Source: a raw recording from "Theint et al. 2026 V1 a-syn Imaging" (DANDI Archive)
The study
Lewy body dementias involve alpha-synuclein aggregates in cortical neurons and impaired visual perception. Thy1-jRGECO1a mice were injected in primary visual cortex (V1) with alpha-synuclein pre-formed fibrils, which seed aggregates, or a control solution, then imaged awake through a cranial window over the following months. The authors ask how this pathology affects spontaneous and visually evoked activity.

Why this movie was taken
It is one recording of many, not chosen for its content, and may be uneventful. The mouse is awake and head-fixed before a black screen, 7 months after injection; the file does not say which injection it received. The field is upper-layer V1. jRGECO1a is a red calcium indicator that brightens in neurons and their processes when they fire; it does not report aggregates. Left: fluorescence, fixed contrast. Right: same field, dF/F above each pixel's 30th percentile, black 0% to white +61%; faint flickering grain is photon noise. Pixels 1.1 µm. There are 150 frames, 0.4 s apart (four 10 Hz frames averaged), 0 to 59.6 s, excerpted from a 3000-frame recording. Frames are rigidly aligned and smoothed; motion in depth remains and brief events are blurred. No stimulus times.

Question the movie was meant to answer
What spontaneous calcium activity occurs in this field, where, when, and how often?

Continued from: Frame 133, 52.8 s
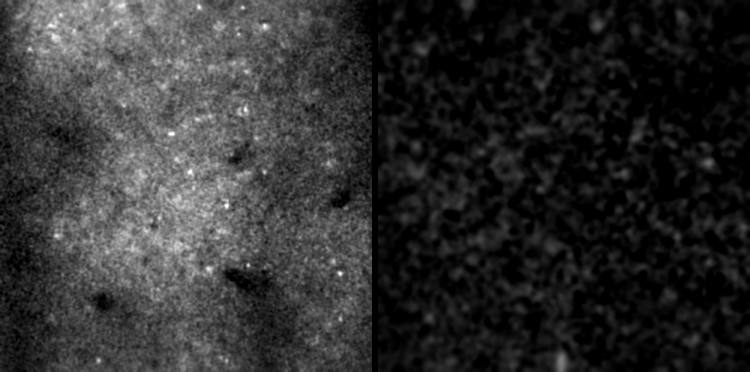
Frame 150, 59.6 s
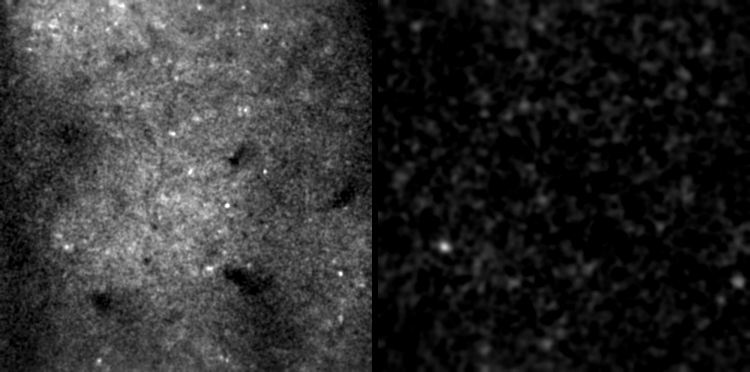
Upper-layer neurons keep firing, mostly singly, until the recording ends. The upper-edge cell that led at 10.0 s is up by 53.2 s, very bright at 54.0 s while the neuropil dims, and gone by 54.8 s, so it probably fired for about a second; it fires again at 57.6 to 58.4 s.

From 55.6 to 56.4 s the field goes almost black except for an upper-left source. The diffuse signal falls about 10% everywhere, while the vessels and persistent bright points look the same, so a lull in shared drive is likelier than depth motion. At 56.8 s a neighbouring upper-left cell and the body beside the central vessel fire, and at 57.2 s the upper-left cell and a cell above the right-hand vessel are strong against dim neuropil, favouring local spiking. The neuron active at the very start is bright once more at 57.6 s.

Neuropil then rises across the field to about 5% above average at 58.8 s, with eight or nine compact sources up at 58.8 and 59.2 s, the second such cluster since 46.0 s and equally compatible with chance overlap. At 59.6 s one left-hand neuron, already up at 59.2 s, and a weaker right-edge source remain; their decay is unseen. Across the minute, activity is sparse and staggered, with no convincing population burst, and several of the same cells fire again and again.

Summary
Spikes let calcium into upper-layer V1 neurons, and jRGECO1a brightens, then fades as calcium is cleared. Over this minute firing was sparse and staggered, and the same cells often returned. One neuron stayed active from 1.2 to 3.6 s and an upper-right cell from 20.0 to 22.4 s. The upper-central cell fired at 6.8–7.6 s, again near 11 and 17–19 s, and in a train of bursts from 41.2 to 48.0 s. Two touching cells near the lower vessel alternated and overlapped at 24.8–28.4 s. An upper-edge cell led at 10.0 and 54.0 s. The typical transient lasted about 0.8 s; only about 2% exceeded 2 s. In V1 of anaesthetised Thy1-jRGECO1a mice the half-decay is 0.11–0.18 s [PMC6181368], yet about half of a typical strong peak remained 0.4 s later, so most transients probably contain continued spiking.

Neuropil rose broadly by up to about 15% (6.4, 9.2, 22.4 s) and fell by up to about 10% (43.2, 44.0, 56.0–56.4 s). Vessels kept their outline and persistent bright points did not follow these swings, so shared synaptic drive is a better explanation than depth motion, although small shifts (perhaps at 6.4–6.8 s) cannot be excluded. Coherent neuropil fluctuation is known in mouse V1 [PMC5519560].

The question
Largely answered for this field. Spontaneous activity consists of brief transients in compact, probably somatic sources across the field. Counting local rises that peak above about 25%, there were roughly 230 transients at about 110 sites, or nearly four per second, with three to four sites active at a time. About half of the sites fired only once, and 29 fired three or more times. The busiest moments were 46.0 s (about eleven sites) and 12.4, 36.4–36.8 and 59.2 s (about nine), little more than independent firing would give. The quietest were 14.8–16.4, 42.8–43.2 and 55.6–56.4 s. The counts depend on the threshold, 0.4 s averaging hides single spikes, some sites may be processes, and silent cells are hard to count. With no known injection and no comparison group, nothing here bears on alpha-synuclein's effect.

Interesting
1. A small set of cells carries much of the activity. The 15 busiest of about 110 sites gave over a third of the transients, among them the upper-central cell (about nine), a cell near the lower vessel (eight) and the upper-edge cell (seven). The neuron bright at 0.0 s fired again at 8.0–8.8, 10.4, 46.0 and 57.6 s. I am confident of the shared sites, less that this exceeds ordinary skew in firing rates. Test: extract traces from all 3000 frames and see whether the same cells lead.

2. Several sharp points persist from 0.0 to 59.6 s and hardly follow the neuropil swings. They could be indicator trapped in lysosomes, known for jRGECO1a, including in Thy1 lines [PMC4846379, PMC6181368], or lipofuscin. One lies within or beside the elongated source active at 30.0 s. Persistence is clear, identity is a guess. Test: spectral imaging, unlabelled littermates and LAMP1 or phospho-synuclein staining afterwards.

3. Neuropil swings are not always uniform: at 33.6 s the upper tissue fell about 11% and the lower only about 4%, while bright points in both halves held steady. This may be local loss of input, for example with a change in arousal; confidence is moderate that it is not tilt, low on its cause. Test: record pupil and locomotion, and image a calcium-insensitive marker alongside.

